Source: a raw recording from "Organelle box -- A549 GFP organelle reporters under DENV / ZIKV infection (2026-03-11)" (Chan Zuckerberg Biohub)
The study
Live A549 human lung adenocarcinoma cells, each well carrying one GFP-tagged organelle marker, were imaged in 3D every 6 h on a spinning-disk confocal, in two uninfected wells, one Dengue-virus well and one Zika-virus well. The collection allows organelle markers to be compared between conditions.

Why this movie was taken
It is one uninfected control field (well A5), one of 17 control fields with this marker. Left: GFP-tagged EDC4, a P-body marker, in grey. Right: label-free phase of the same field, one plane. There are only 4 frames, at 0, 6, 12 and 18 h after the first; in infected wells filming began a few hours after virus was added. Scale 0.353 µm per pixel, each panel about 210 µm wide. GFP is a maximum projection that may not span the whole cell depth, reduced in size, gamma 0.7, fixed contrast; bright parts can saturate. Bleaching, drift and focus are uncorrected. Cells can move, divide or detach unseen between frames. No nuclear or membrane channel is shown. The field was not chosen for what it shows and may be uneventful.

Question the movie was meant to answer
Without virus, how are the EDC4 signal and the cells' shape, number and arrangement at each time point, and do they change over 18 h?

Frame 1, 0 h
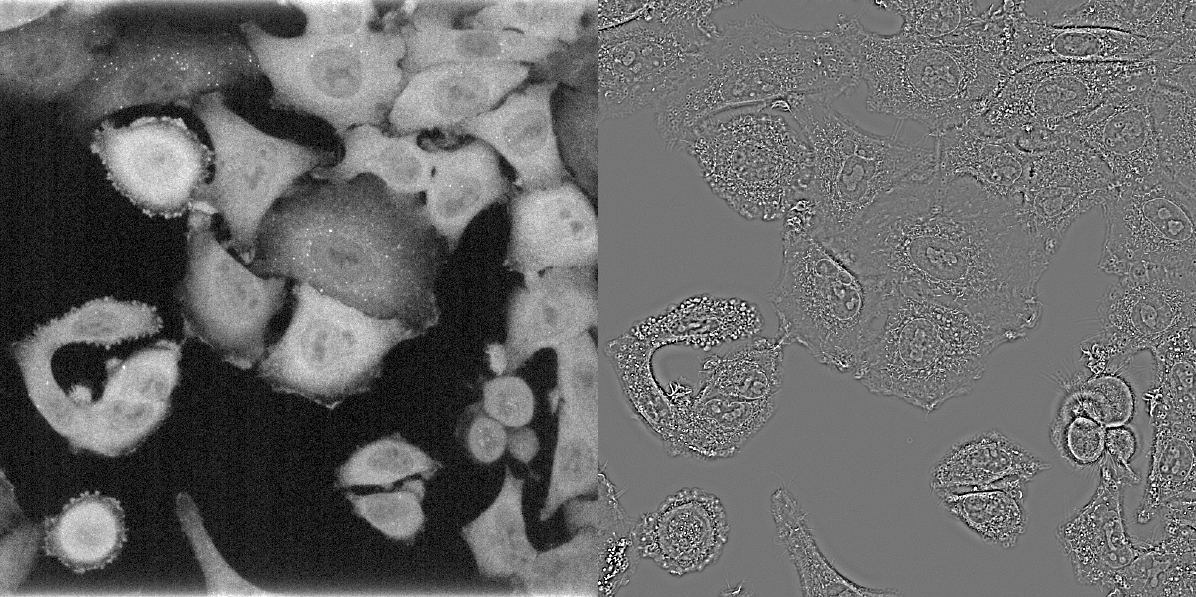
These A549 epithelial cells carry GFP-tagged EDC4, a scaffold for the decapping enzyme DCP2 that also helps recruit XRN1, the nuclease that degrades decapped transcripts [PMC13103063]. EDC4 marks P-bodies, the cytoplasmic condensates where decapping factors gather with untranslated mRNA. In other work, flaviviruses stall XRN1 with their own RNA and disrupt P-bodies [PMC3939463], so this uninfected field supplies a baseline for cell-to-cell variation and change over time.

At the start, most of the EDC4-GFP signal is diffuse. It fills the cytoplasm and appears about as strong over nuclei, with darker nucleoli; the projection adds cytoplasm above and below each nucleus, and free tag would look the same, so the nuclear share is uncertain. Two dim, spread cells hold most of the clear P-bodies: the large cell of the central group has about ten, mostly around its nucleus, plus fainter ones, and a flat cell above it has about fifteen. Brighter neighbours show few, although puncta of this brightness should stand out in most of them, so they probably do condense less EDC4.

The cells form a loose, subconfluent sheet with open ground. Most are spread with ruffled margins, while two rounder, bright cells have knobbly edges. A closely apposed pair may be recent daughters. The cluster of small, smooth spheres could be dividing, poorly attached or dying cells; a single frame cannot distinguish these.

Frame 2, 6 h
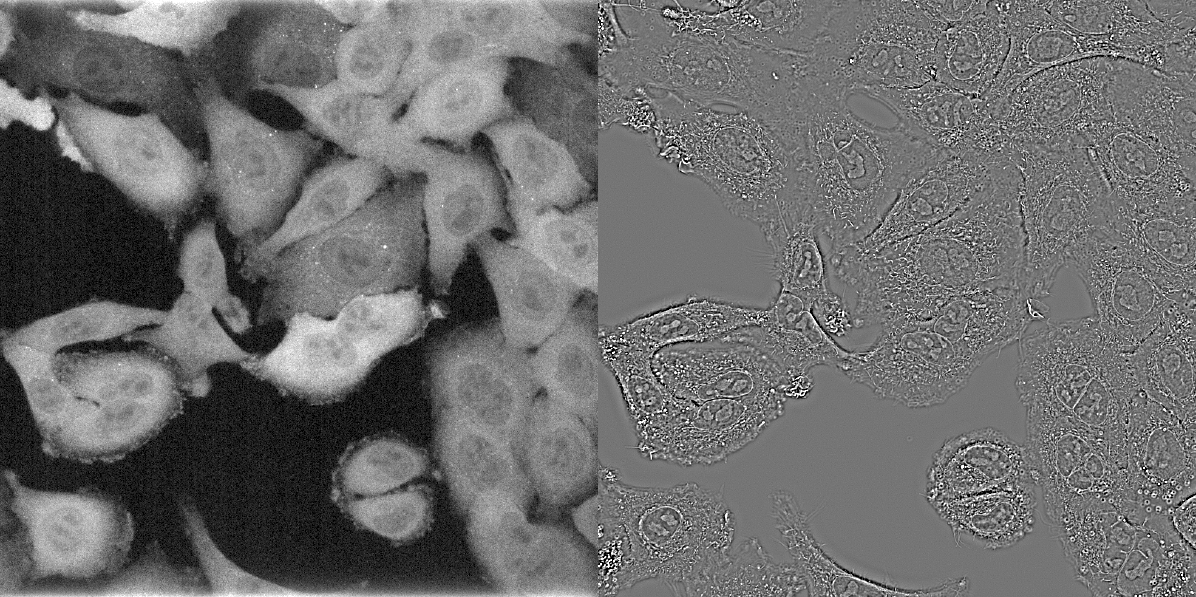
Over these 6 h the control cells stay motile and spread, while EDC4 remains mostly diffuse and clear P-bodies become fewer. Both rounded, knobbly cells have flattened, one against its neighbours at the upper left of the open ground and the other at the lower left, so their compact shape was temporary. Bright, blebbing cell material now lies along the upper-left margin. Left of the large central cell, two small cells stand where one broad outline was, the lower already touching the left-hand group. That outline held more than one nuclear profile at 0 h, so separating daughters or two overlapping cells both fit. The bright cell below the central one now clearly shows two nuclei, but nucleoli already lay outside its single outlined nucleus at 0 h, so a nucleus hidden earlier is as likely as a new division.

The sphere cluster is gone and flat cells fill that area; the spheres may have spread, or detached. One of these flat cells holds two nuclei pressed together along a straight interface, with no visible cell boundary between them. The apposed pair stays together.

The large central cell covers less ground and falls from about ten clear puncta to three. The flat cell now above the open ground, probably the one rich in puncta before, has almost none although it is still thin and dim. The triangular cell shows two it lacked. P-bodies therefore come and go from view without virus; dissolution or movement out of focus could cause this.

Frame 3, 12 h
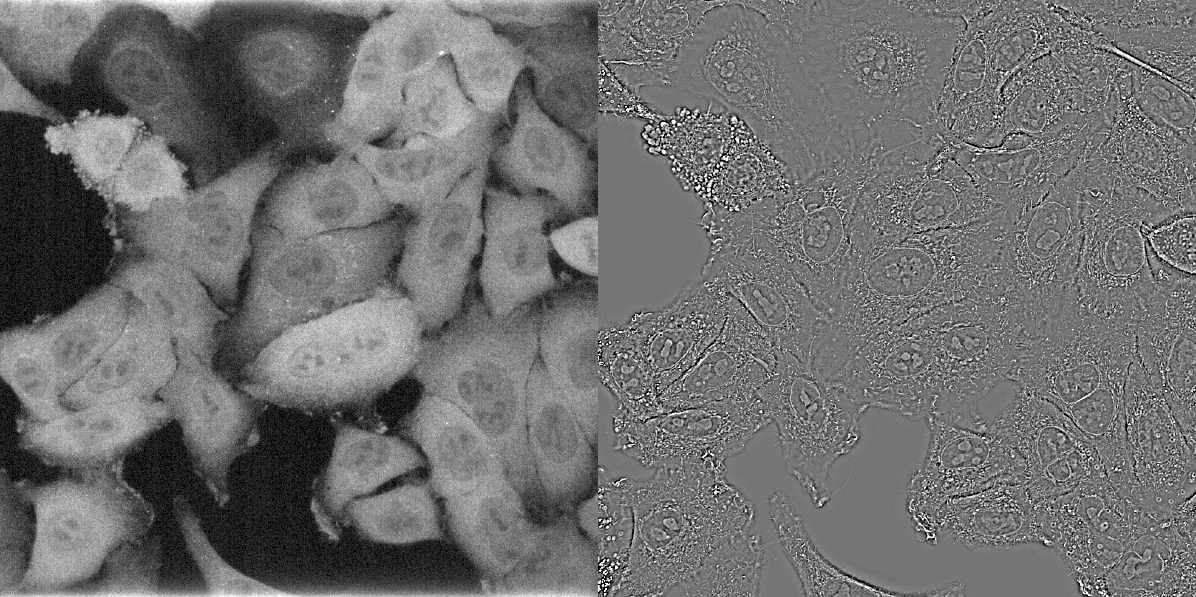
The control sheet keeps closing through spreading, while EDC4 stays mainly diffuse. The two small cells left of the large central cell have widened and filled much of the gap to the left-hand group they had already touched. In that group, boundaries now separate nuclei that seemed to share one ruffled outline. The apposed pair has flattened, become angular and met the sheet on its right, still with a cleft between its cells, as expected for sisters settling after division.

At the upper-left margin, a compact, blebbing pair sits where a broad cell lay. They could be daughters still respreading, cells that have contracted under stress, or the broad cell joined by the blebbing material that lay on this margin at 6 h. The bright central cell still has two nuclei and no visible boundary between them, and so does the lower-right cell with the flat interface between its nuclei. Sisters would normally have separated by now, so both favour binucleation over completed division.

The large central cell has lost nearly all its clear puncta, keeping only faint perinuclear mottling, and the triangular cell shows none. Most of the remaining clear P-bodies lie in or near a dim, flat cell at the top of the field. Puncta of the earlier brightness should still be visible, so remodelling of P-bodies or a shift in focal depth is more likely than masking by the soluble pool.

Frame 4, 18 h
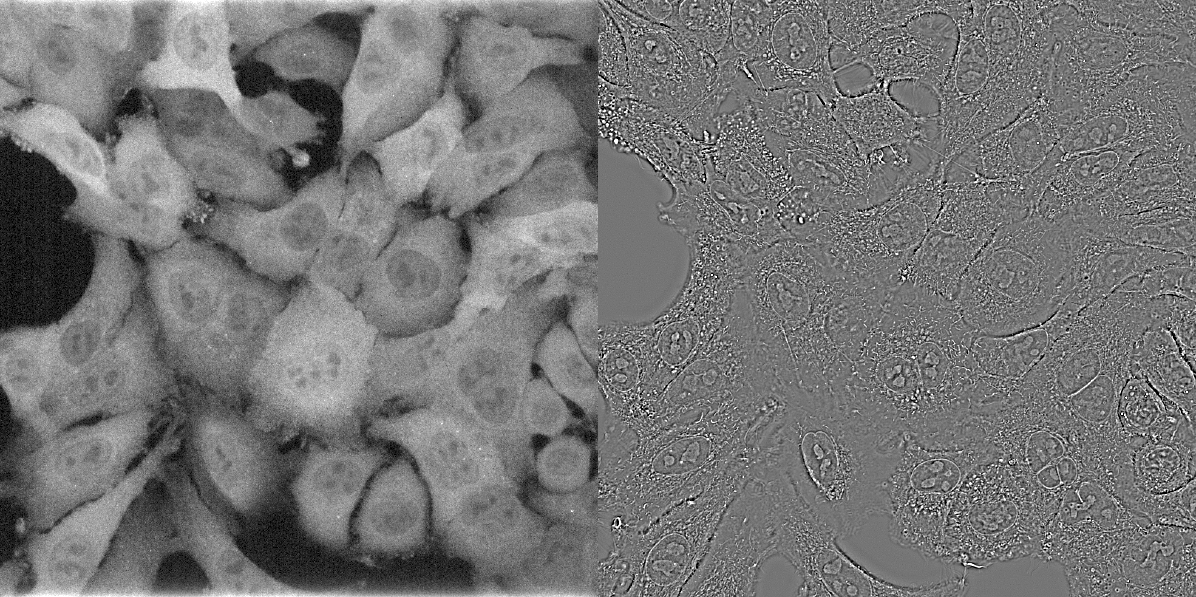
The control sheet becomes nearly confluent as its cells rearrange, covering over 90% of the field, with EDC4 still mostly diffuse and P-bodies few and tiny. Where the knobbly pair sat, a bright, elongated cell now lines the open ground beside a flatter cell with a frayed edge. If these are the same two, they have recovered from a temporary contraction, favouring respreading over death, though the 6 h gap prevents secure tracking.

Elongated cells now cross much of the lower open ground, while a gap has opened among the cells at the top, so closure is not one-way. The apposed pair remains side by side across its cleft. At the lower right, two compact, rounded cells could be recent daughters. The bright central cell still appears to hold two nuclei, and the nearby lower-right cell keeps its two nuclei pressed together for a third frame, supporting binucleation in both.

The large central cell cannot be identified confidently, so its puncta cannot be followed further. Across the field, however, clear cytoplasmic puncta have fallen from roughly 35 at 0 h to about 7, although more cells are in view and the diffuse signal is about as bright as at the start. Uninfected cells therefore change shape and neighbours substantially, probably increase in number, and show fewer visible P-bodies. As the sheet fills in, the cells may condense less EDC4, or thicken and carry puncta out of the imaged depth.

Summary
EDC4 is a scaffold for DCP2, which removes mRNA caps before XRN1 degrades the transcript. EDC4-GFP reports both P-bodies and diffuse signal, which is probably soluble protein, although free tag would look the same. In these uninfected A549 cells the diffuse signal dominates throughout, and P-bodies are few and small. At 0 h they are clearest in the large, spread central cell (about ten) and a flat cell above it (about fifteen). By 6 h the central cell keeps about three and the triangular cell beside it shows two. At 12 h the central cell has almost none and a dim, flat cell at the top has the most; at 18 h few stand out anywhere.

The cells also change strongly. At 0 h they form a loose sheet with rounded, knobbly cells and a sphere cluster. By 6 h the rounded cells have flattened and the cluster is gone, and by 12 h neighbours have filled gaps and the apposed pair has joined the sheet. At 18 h the field is nearly full, although a gap has opened near the top. Spreading, migration and probably division close the sheet, but no division was caught in progress.

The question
The movie answers this in part. Without virus, EDC4 is mostly diffuse in all four frames, and its brightness varies widely between neighbours. Cells cover roughly 60–70% of the field at 0 h and over 90% at 18 h, and take new shapes and neighbours. More nuclei are visible at 18 h, but division cannot be separated from cells entering the field. Clear cytoplasmic puncta fall from roughly 35 to 15, 10 and 7, while the diffuse signal stays within about 10% of its starting level, so general bleaching or masking does not explain the loss. Faint puncta also become sparser in three other control fields from both wells, so the decline is not peculiar to this field; denser growth, repeated imaging or thicker cells could cause it. Fewer puncta in an infected well therefore need not mean a viral effect. This field is not the whole normal range either: in two of those control fields, a few cells carry many large, bright condensates, with dark nuclei and little diffuse signal, from 0 to 18 h. A comparison with virus must match time and separate these two kinds of cell.

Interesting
1. P-bodies are clearest in dim, widely spread cells (0 to 12 h). Thin cytoplasm could make puncta easier to see, but puncta of this brightness should be visible in most brighter cells too, and an equally dim, flat cell at 6 h has almost none. I favour a real difference in condensation, perhaps with cell-cycle stage, since in other cells P-body numbers rise in S/G2 and P-bodies vanish in mitosis [PMC3534667]. Confidence is low to moderate because thickness and focal depth were not measured. Counting puncta in full 3D stacks with a cell-cycle reporter and endogenous DCP1A staining would test this.

2. The bright cell below the large central one holds two nuclei from 6 to 18 h, perhaps already at 0 h, with no visible boundary between them. A cell at the lower right also keeps two nuclei pressed together along a flat interface from 6 to 18 h. Failed cytokinesis is plausible; fusion, a deeply cleft nucleus or overlapping cells are alternatives. Confidence in binucleation is moderate, and in its cause low. Membrane and DNA labels, filmed every few minutes, would distinguish them.

3. Compact, bright cells with knobbly edges appear at 0 h and again as a pair at 12 h, and spread cells occupy their places in the next frame. This could be respreading after division or reversible contraction, with thickness probably adding to the brightness. Confidence is low because of the 6 h gaps. Faster filming with a mitotic reporter and a caspase dye would test this.

